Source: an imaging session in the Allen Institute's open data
# Somatostatin cells that answer blinks, gaps and one moment of a film

Two inhibitory neurons in this mouse, in different visual areas, were nearly silent for most of the session. Now and then they erupted together, with some of the largest signals in the recording. The pictures on the screen did not explain these bursts. The eye camera did: the mouse had just closed its eye.

These two were not the only specialists among the 72 somatostatin-line cells recorded. Nine cells became more active when an expected picture was left out. Two others all but ignored an hour of pictures and then fired at one moment of a film, every time it came round. Even the conventional, picture-driven majority divided by depth in how it met a new picture. In this mouse, one genetically labelled population supplied several differently timed signals, some of them opposite in sign.

## The circuit and the experiment

Somatostatin (SST) interneurons mainly inhibit the dendrites of pyramidal cells, the excitatory neurons of cortex. They are driven by nearby pyramidal cells through synapses that strengthen with repeated firing, so their inhibition tends to arrive late and to build with sustained activity. They also inhibit, and are inhibited by, interneurons that make vasoactive intestinal peptide (VIP). In primary visual cortex, SST cells favour strong stimuli and VIP cells weak ones (Millman et al., 2020, PMC7591255). The usual picture is a seesaw, with SST cells on the side of strong visual drive.

The animal was a seven-month-old female whose SST-line cells made the calcium indicator GCaMP6f. Two-photon imaging followed 32 cells in primary visual cortex (V1) and 40 in the neighbouring lateromedial area (LM), about 11 times a second. Cells lay at nominal depths of 75, 150 and 225 µm in both areas, and at 300 µm in LM. Activity is given as the percentage rise of fluorescence above rest, an indirect measure of firing.

The mouse had been trained to report changes in a stream of pictures, but on this day she only watched, without licking or reward. The eight natural pictures were fairly new to her, seen in just one earlier session. For an hour, a picture appeared for 0.25 s every 0.75 s, with grey in between. Its identity changed 355 times, and 175 flashes were omitted. Five minutes of grey screen came before and after, and the session ended with ten showings of a 30-second film. She ran for only 3% of the picture hour.

## Two cells report that the eye is shut

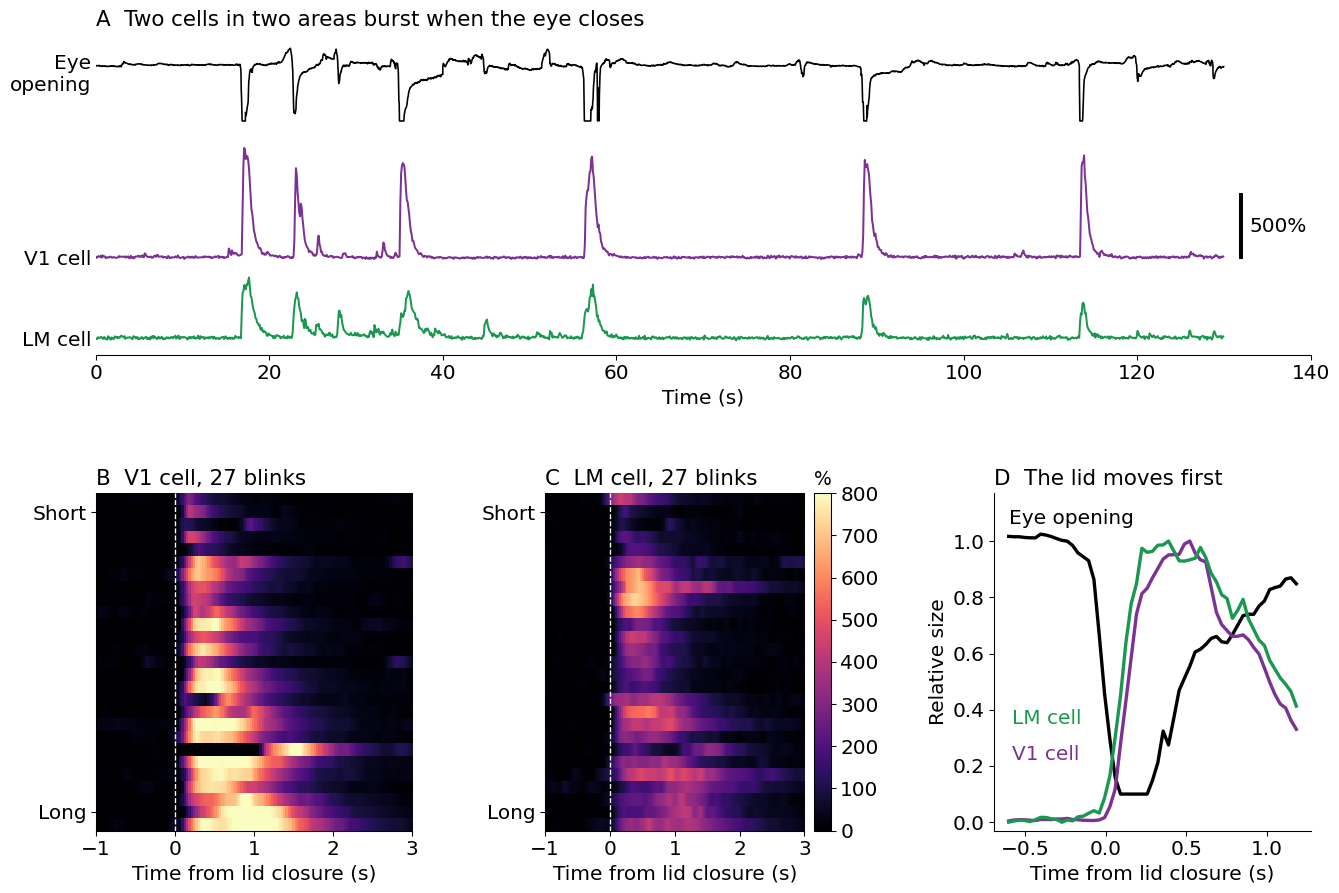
The mouse blinked only 30 times, counting closures that hid more than half of the eye. Twenty-seven of these came before the film. They were slow, typically lasting half a second, and most fell in three spells of squinting. One V1 cell at 150 µm and one LM cell at 75 µm responded to all 27, with median peaks of about 720% and 390%. A flash of its favourite picture raised a typical picture-driven cell by 18%.

The two cells did little else. Of their bursts larger than 300%, 24 of 25 in the V1 cell and all 20 in the LM cell came with a blink. Their activity correlated at 0.76 over the session, but at 0.02 once the seconds around lid movements were left out.

Both cells followed the lid. They reached half their peak 0.10 to 0.14 s after the eye was half shut, about the delay of an ordinary visual response. Longer closures gave more activity, closely so in the V1 cell (rank correlation 0.88) and more loosely in the LM cell (0.49). Their thresholds differed. Three of seven partial closures drove the LM cell above 200%, while none moved the V1 cell beyond about 30%.

Brain movement does not account for the bursts. The tissue shifted only slightly during blinks, and larger shifts at other times left both cells at rest. The surrounding mesh of axons and dendrites, the neuropil, brightened less than a tenth as much as the cells. Neither cell responded to 127 quick eye movements made with the lid open. Seven other cells, six of them in LM, gave clear but smaller blink responses of 12–75%.

The likeliest mechanism is a response to sudden darkening of a large part of the visual field. The six blinks made in front of a blank grey screen worked well, so no picture had to vanish. Three short blinks during the film gave peaks of only about 60–70% in both cells. A busy scene may have held them down, but all three came within eight seconds, perhaps in one bout of grooming. In monkeys, a minority of visual cortical neurons distinguish blinks from external darkening (reviewed by Willett et al., 2023, PMC10466800). This session included no such comparison, so a touch or motor signal from the lid remains possible. As a guess, inhibition that lasts as long as the closure could help to mute the disturbance that a blink causes.

## Nine cells are active when the picture is absent

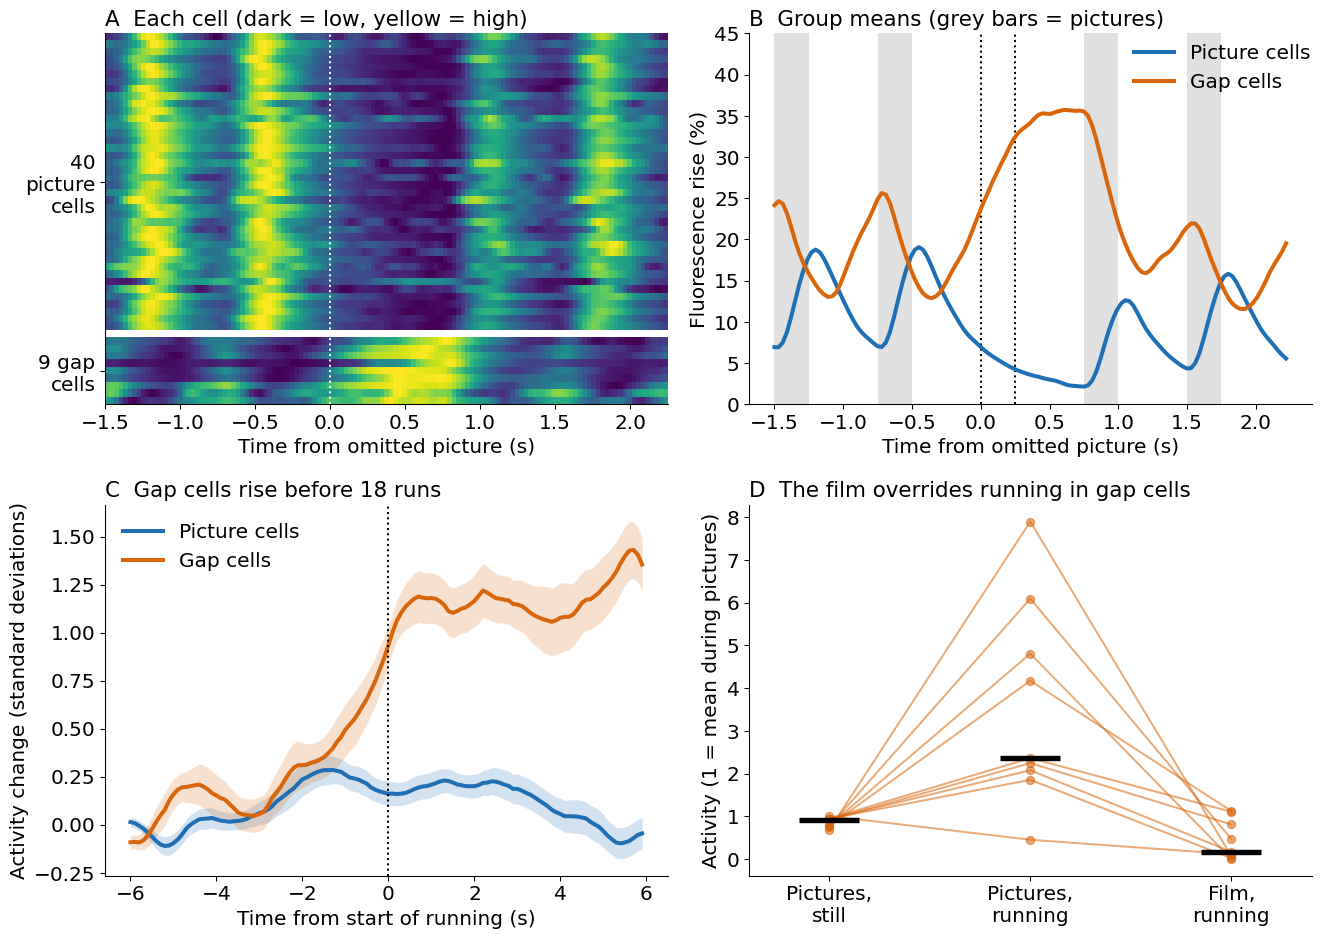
Forty cells (56%), here called picture cells, behaved as SST cells are expected to. They reached half their response 0.15 s after a picture appeared and peaked at 0.30 s. When a flash was omitted, all 40 simply faded.

Nine cells (12.5%), here called gap cells, did the reverse. Five of them climbed clearly during the ordinary grey intervals, peaked just as the next picture arrived, and fell to a trough about 0.4 s later. In the other four this rhythm was faint or absent. When the picture failed to come, the nine rose to a median 1.7 times their usual peak and stayed high until the next flash. Six were in V1 and three in LM. Their omission responses ranged from a marginal 2% to 51% above the level after a normal flash. These are averages of sporadic bursts: each cell clearly exceeded its usual range on only 9–31% of omissions. Eight of the cells could be identified from half of the omissions and confirmed on the other half. The responses persisted when the mouse was still and were weaker or absent in the neuropil.

This pattern is best known from VIP cells (Garrett et al., 2020, PMC7043888). With familiar pictures in the same task, the SST population as a whole dips slightly after an omission (Najafi et al., 2025, PMC11787536). The average dipped here too, concealing the one cell in eight that moved the other way.

Most gap cells probably do not signal surprise. As a group they passed smoothly through the moment when the picture was due, without a new upswing, although one V1 cell rose only after that moment. None responded significantly to a change of picture, the other unpredictable event. A simpler account is that each picture inhibits them and they then rebound. Their activity during omissions was 1.9 times their average on a prolonged grey screen, which fits a rebound. In seven of the nine, activity also depended on which picture was being repeated, by a factor of about 2 to 10. Other work has likewise traced ramping in passively viewing mice to recovery from the last stimulus (Huang et al., 2026, PMC13496207).

The source of any such inhibition is unknown. Picture cells are active at the right time, but their flash-to-flash fluctuations were unrelated to those of gap cells (median correlation 0.02), which gives no support to a direct link.

## Gap cells rise with running, but not during the film

Gap cells were more tied to the animal's state than picture cells were. During the picture hour, running raised activity in eight of the nine, by a median factor of 2.5 across the group, and halved it in the ninth. Picture cells had a median factor of 1.05, with individual cells going either way. Even when the mouse was still, gap cells followed pupil size more closely than picture cells did (median correlations 0.20 and 0.07).

The rise began before the wheel turned. The group was already above its earlier level in the last 1.5 s before 15 of 18 runs, although only four cells led consistently. Picture cells rose too, by less than half as much relative to their usual fluctuations. Gap cells were halfway up about 0.7 s before the run, and the pupil at about 0.9 s before. The brain often shifted slightly at this time too, so the cells may follow early arousal or a change of posture.

The film overrode this drive, at least in its first 15 s, where nine-tenths of the film's running fell. When the mouse ran during the film, all nine gap cells were less active than when she ran during the pictures, typically at about a tenth of that level. The exact figure depends on the allowance made for neuropil, and is about a third with no allowance at all.

The effect of running on SST cells is known to depend on what is on the screen. Usually, though, running excites them more during visual stimulation than in darkness (Pakan et al., 2016, PMC5030095; Dipoppa et al., 2018, PMC5946730). Gap cells may instead combine an excitatory arousal input with a stronger, visually driven inhibition. Flashed pictures leave half-second openings through which arousal could act, and a continuous film leaves few.

## Picture cells are selective and mostly keep their preferences

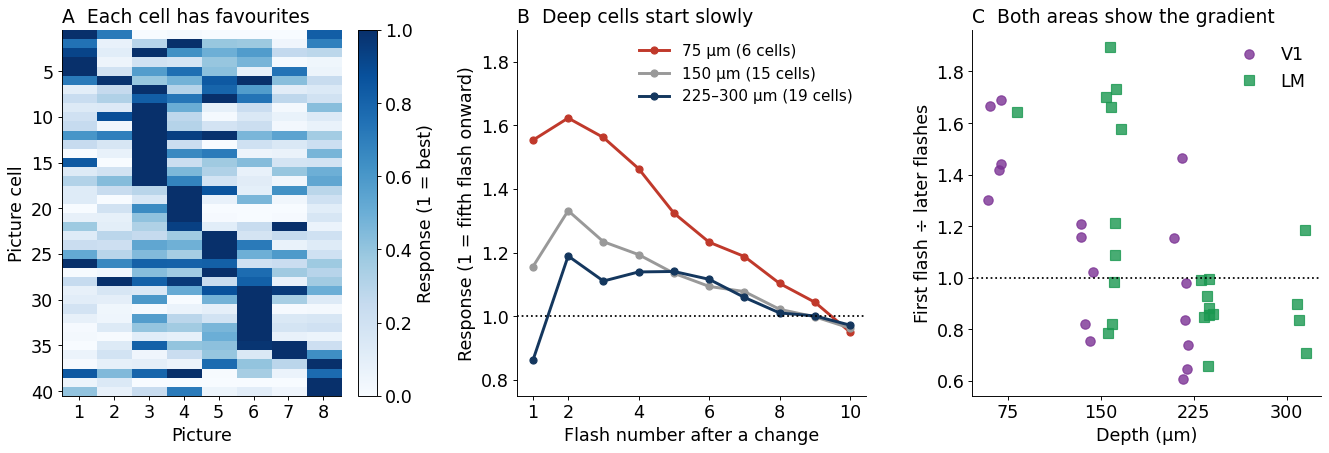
Picture cells did not merely report how much was on the screen. All 40 distinguished among the pictures. On held-out presentations, the typical cell's average response to the other seven was 29% of its response to its favourite. Every picture was the favourite of at least one cell. Together, the 40 cells identified the picture on 95% of single flashes, where chance is 12.5%. Such selectivity suggests that each cell draws on a limited set of pyramidal cells, or on a small patch of the visual field, so that each picture recruits its own pattern of inhibition.

These preferences largely lasted the hour. A cell's profile across the eight pictures correlated at a median 0.88 between the first and last 20 minutes, and the early population pattern still identified 90% of late flashes. There was some drift. Sampling noise alone would have given a correlation of 0.97, and 25 cells kept the same favourite where about 32 would be expected.

The population did not tire of these fairly new pictures: late responses were a median 95% of early ones. Individual cells grew or shrank considerably, but those changes tracked their resting brightness (rank correlation 0.78). Slow drift of the focal plane could produce that, so it should not be read as learning.

## Shallow cells greet a new picture, and deep cells need a second look

Taken together, picture cells appeared indifferent to change. Averaged over all eight pictures, their response to the first flash of a new picture was a median 0.99 times their response from the fifth flash onward, allowing for calcium left over from the preceding flash. That average hid two opposite behaviours.

At 75 µm, all six picture cells responded more to the first flash, by a median factor of 1.54. They stayed high for about three flashes and then declined over the next five seconds. At 150 µm the factor was 1.16, with cells on both sides of one. At 225–300 µm it was 0.86, and 16 of the 19 cells responded less to the new picture than to the well-repeated one. These deep cells rose a flash later. Eighteen of the 19 grew from the first flash to the second, where the median reached 1.19, before slowly declining.

The gradient appeared separately in V1 and LM (rank correlations with depth of −0.67 and −0.54). It held when the mouse was still, and among cells that shared a favourite picture. The shallow cells' boost came mostly from their less preferred pictures: for favourites alone, the factor was about 1.1 at 75 µm and 0.75 in deep cells. Each cell's tendency was consistent between the two halves of the hour (0.89). The main caution is that each depth in each area was a single field of view, and five of the six shallowest cells came from one of them.

Two processes probably compete. Pyramidal input adapts as a picture repeats, which favours the first flash. The synapses onto SST cells facilitate (Stachniak et al., 2023, PMC10601374), which favours later ones. Shallow cells may be dominated by the first process and deep cells by the second, although this would require facilitation to outlast the half-second gap. Alternatively, a change could recruit VIP cells that briefly restrain the deep cells. On either account, the first flash of a new picture tilts SST activity toward the shallowest cells, and the second flash brings in the deep ones.

## The film's best moments outdo the best picture

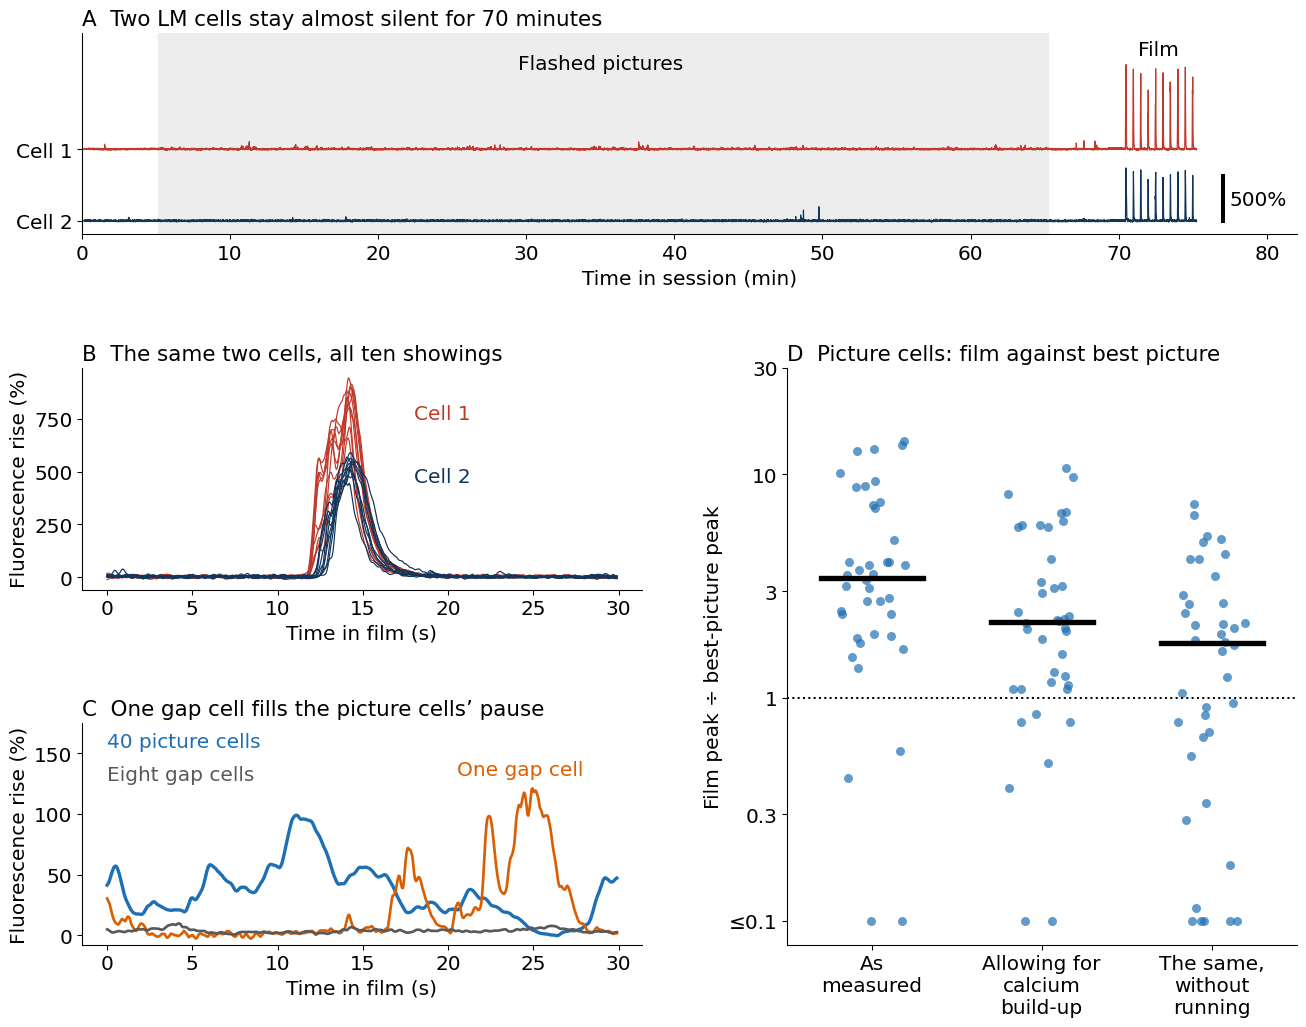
The flashed pictures did not use these cells' full range. In 36 of the 40 picture cells, the best moment of the film gave a higher peak than the best picture, and the median ratio across all 40 was about 3.5. The responses were repeatable, with a median correlation of 0.78 between single showings.

Much of that margin reflects duration and state. Calcium accumulates during a long stimulus, and allowing for this cut the ratio to 2.2. The mouse was also more aroused by the film, running for 42% of its first 15 s and 5% of its last 15 s. In two late showings with almost no running, the ratio fell further, to 1.7, with 24 cells still favouring the film.

In still periods with similar pupil size, average activity was 2.1 times that during the picture hour, but pictures were on screen only a third of the time. Over its whole length, the film drove the typical cell about as hard as repeated flashes of its favourite picture (ratio 1.2).

Sustained, moving input should suit cells with facilitating synapses, but a film also offers more scenes to match than eight pictures do. The preference was not universal. One LM cell peaked above 100% for its favourite picture and stayed near rest in the film. Gap cells were quiet for most of the film. One of them, in LM, rose to about 120% around 25 s, as the picture cells approached their minimum, while the other eight barely stirred.

## Two cells wait for a single moment

The most extreme selectivity belonged to two LM cells at 75 µm, lying well apart in the same field. For 70 minutes they gave only rare small transients, and their best pictures produced average peaks of about 10% and 3%. In the film they rose to about 780% and 500%. Both peaked 14.2 s after its start, in a burst a little over two seconds wide. They did so on all ten showings, whether the mouse ran or sat, with correlations of 0.97 and 0.96 between showings. For the rest of the film they were silent.

Their bursts began at about 12 s, just after the picture cells' largest surge, but did not simply ride it. By 14.2 s the typical LM picture cell had fallen to about a quarter of its own film peak. A high threshold combined with tuning to a particular motion or shape would explain their behaviour, but the film's frames were not available to identify the trigger. Judged on pictures alone, both cells would have been passed over.

## What the session suggests

Among these cells, one group followed the identity of a picture, another its absence and the animal's arousal, and a few followed rare events. Nineteen fitted none of these groups. Both pairs of extreme specialists, and eight of the nine gap cells, lay at 150 µm or shallower. Deeper cells were more uniform: 19 of 23 were picture cells, against 21 of 49 above them. The numbers are too small to establish that the specialists are confined to the upper layers.

Whether these groups are molecular subtypes is open. Fine subtypes of cortical interneuron do differ in how they follow brain state (Bugeon et al., 2022, PMC9279161). The genetic line used here also labels some fast-spiking cells of another class, about 3% of labelled cells in upper V1 and 6–10% elsewhere (Hu et al., 2013, PMC3857604). Any one of the rare cells might therefore not be a true SST neuron. This is one session in one mouse, and the cells' targets were not recorded. Within those limits, the cortex here had active SST-line cells during pictures, between pictures and with the eye shut, and largely different cells served each condition.

